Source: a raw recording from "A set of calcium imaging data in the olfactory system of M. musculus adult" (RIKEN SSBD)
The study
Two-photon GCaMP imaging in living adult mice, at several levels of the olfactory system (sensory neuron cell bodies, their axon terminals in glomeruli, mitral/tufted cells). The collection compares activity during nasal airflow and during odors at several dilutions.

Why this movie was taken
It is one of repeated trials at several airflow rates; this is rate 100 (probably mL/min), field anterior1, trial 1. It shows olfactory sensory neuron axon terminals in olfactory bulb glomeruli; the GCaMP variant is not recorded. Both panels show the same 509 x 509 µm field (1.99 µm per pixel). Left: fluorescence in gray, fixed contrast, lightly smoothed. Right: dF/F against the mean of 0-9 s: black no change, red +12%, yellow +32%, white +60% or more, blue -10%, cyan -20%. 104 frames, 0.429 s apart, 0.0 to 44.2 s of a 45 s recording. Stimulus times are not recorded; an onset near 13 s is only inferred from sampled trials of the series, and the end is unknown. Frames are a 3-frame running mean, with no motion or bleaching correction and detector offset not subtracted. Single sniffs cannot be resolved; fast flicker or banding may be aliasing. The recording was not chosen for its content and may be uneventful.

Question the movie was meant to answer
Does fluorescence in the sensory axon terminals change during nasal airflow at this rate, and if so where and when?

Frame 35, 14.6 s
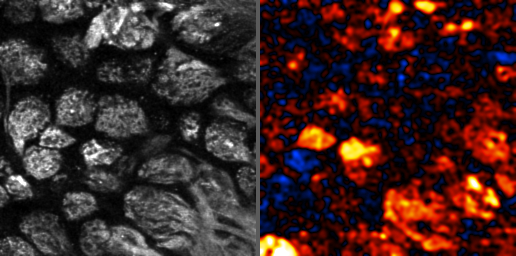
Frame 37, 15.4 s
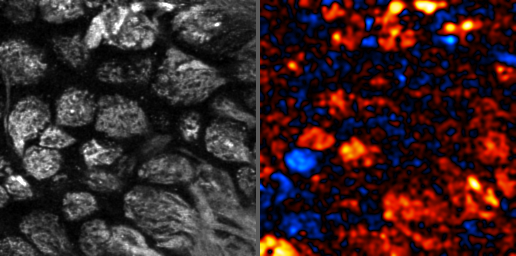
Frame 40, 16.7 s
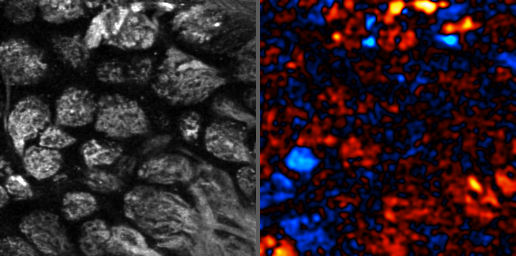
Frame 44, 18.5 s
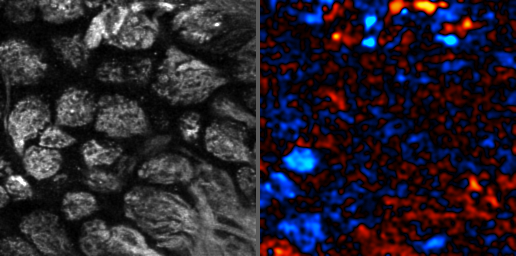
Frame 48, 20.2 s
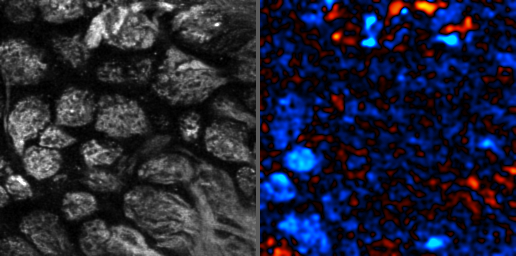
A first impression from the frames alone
Sensory terminals of one glomerulus lose calcium while the touching neighbour gains it. Within about 1 s of the first excitation the round glomerulus dims across its whole outline (about -5% at 14.6 s, -12% at 15.4 s, about -16% at 18.5 s), while the small glomerulus above it is strongly positive. It stays low long after that neighbour has adapted, then starts recovering when the maintained excitation elsewhere stops (about 24.5-25.7 s). Notes report the same dip in repeat trials. The dip needs ongoing terminal calcium to lose, so these axons probably had tonic or breathing-linked input before airflow. Either airflow silences that receptor type in the nose, or interneurons reduce presynaptic calcium entry through GABA-B or D2 receptors. Its tracking of the whole stimulus rather than the neighbour's burst argues against simple lateral inhibition driven only by that neighbour.

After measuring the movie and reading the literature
Nasal airflow dims one smell-input cluster
In six of six trials of one mouse brain field, air flowing through the nose made the nerve endings in one smell-input cluster lose calcium-sensor signal while the cluster touching it gained signal, and the cause is untested.

What cannot be tested here comes first: there is no calcium-insensitive channel, z-stack, drug, cell-body recording or zero-flow trial. The dimming is seen; its cause and site are not.

Each olfactory bulb glomerulus gathers axons of sensory neurons that share one receptor. In this movie nasal airflow excites several glomeruli within about a second. One bright, round glomerulus does the opposite: it falls 5.8% by 14.6 s and 18% by 18.5 s, while the touching neighbour peaks at +37% and adapts. The dip fills the outline and half-recovers near 25 s.

It repeats in six of six trials, all of one field and probably one animal. Normalised to unresponsive glomeruli it deepens from -9% at rate 50 to -35% at 300. Raw values do not show a significant trend (p 0.23), because the rate-50 trial fades everywhere and the controls brighten at 300; from 100 upward the raw dip does deepen. Of 26 outlined regions, two meet a strict dimming rule in all three rate-100 trials and a third just misses. One of these three does not grow with flow.

Processing is unlikely to produce this: temporal averaging blurs onset but cannot create a sustained loss in one outline across separate recordings. Lateral shift is about a tenth of a pixel, and silent glomeruli keep their texture at 300, though this glomerulus's own texture changes.

I favour reduced ongoing activity of that receptor type in the nose (about 55%). Two other regions touching the same excited neighbour do not dim clearly at rate 100, and distance to excited regions does not predict dimming (rho 0.21, p 0.35). Presynaptic inhibition remains a serious rival (about 35%): a filtered neighbour trace beats the stimulus period in three of six trials, one touching region reaches -6% at 300, baseline noise gives no sign of tonic firing, and pooled, distance-independent inhibition would pass my tests. The reader's time-course argument against lateral inhibition is therefore weak.

The nearest paper I opened, PMC7335155, mentions inhibitory responses in sensory-axon glomeruli with odours; PMC13116878 ties basal glomerular activity to airflow. What is left as new is a decrease triggered by airflow itself. The likely source, Iwata et al. 2017, could not be read, so it may already show this. I call it a real, repeatable new case of a known kind. Imaging matching cell bodies, and local GABA-B and D2 blockers, would decide the mechanism.

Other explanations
1. Presynaptic inhibition (GABA-B or D2) from active glomeruli, about 35%. For: the dip begins one or two frames after excitation and half-recovers at 22-28 s; a filtered neighbour trace beats a stimulus box at 50 (R2 0.69 against 0.57), 200 (0.94/0.89) and 300 (0.95/0.93), and loses at 100 (0.75-0.81 against 0.82-0.86). Against: two other regions touching the same neighbour do not dim clearly at rate 100, and there is no proximity effect.
2. Blood-volume absorption or intrinsic signal, about 5%. For: slow time course. Against: sharp outline, up to -28% raw, neighbours unaffected.
3. Depth shift confined to one glomerulus, about 3%. For: its own texture changes (r 0.857 at 300). Against: nearby textures preserved and the texture largely returns after rate 100 (0.975-0.979).
4. Bleaching or laser drift: a real global fade in 50_3, not the local dip.
5. An odour contaminant in the air acting as an inverse agonist: inside the nasal reading, not separable here.

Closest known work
Nearest opened: PMC7335155 (passages): mouse OSN terminals and somata, odours at constant 100 mL/min airflow; states that inhibitory responses were more easily detected in glomeruli than in cell bodies. Same: inhibitory responses in sensory-axon glomeruli. Differs: odour is the stimulus. What is left as new is a decrease triggered by airflow itself, in one glomerulus and clearly in two or three of 26 regions. It cites Inagaki et al. 2020 (widespread inhibition in OSNs in vivo), not returned by search and not read.
PMC13116878 (opened in part): basal glomerular activity map in awake mice; nostril plugging lowers it, some glomeruli slightly rise or fall under air or odour manipulations, graded decreases proposed. Differs: mixed labelling of axons and bulb neurons, slow ratio maps.
PMC6597857 (passages): suppression by inhaled clean air in mitral/tufted cells. Differs: postsynaptic.
PMC9352350 (keyword passages): no suppression of OSN input in the passages returned.
PMC3027679 (abstract opening only): nasal flow rate and bulbar odour responses in rat; not opened.

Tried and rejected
- In-plane drift: at most 0.15 px in most movies and 0.2 px in 100_2 over the field, 0.12 px locally.
- Depth shift: silent controls keep texture; not fully excluded for one glomerulus.
- Chance: the pre-stimulus null gives 0-0.6% of pixels below -8%, against 9-21% in the stimulus window.
- Flow grading as a raw-signal fact: rejected over all six trials (p 0.23); it holds only after normalisation, or raw from 100 upward (means -15, -20, -28%).
- Flow grading as a property of every dimming glomerulus: rejected; x45,y234 gives -10, -13, -12, -15, -11, -9% from 50 to 300.
- The reader's claim that time course argues against neighbour-driven inhibition: weak, box and neighbour models win three trials each.
- Dimming follows resting brightness: not so, dimming glomeruli range from F0 37 to 126.
- Baseline fluctuation as a sign of tonic activity: none beyond controls.

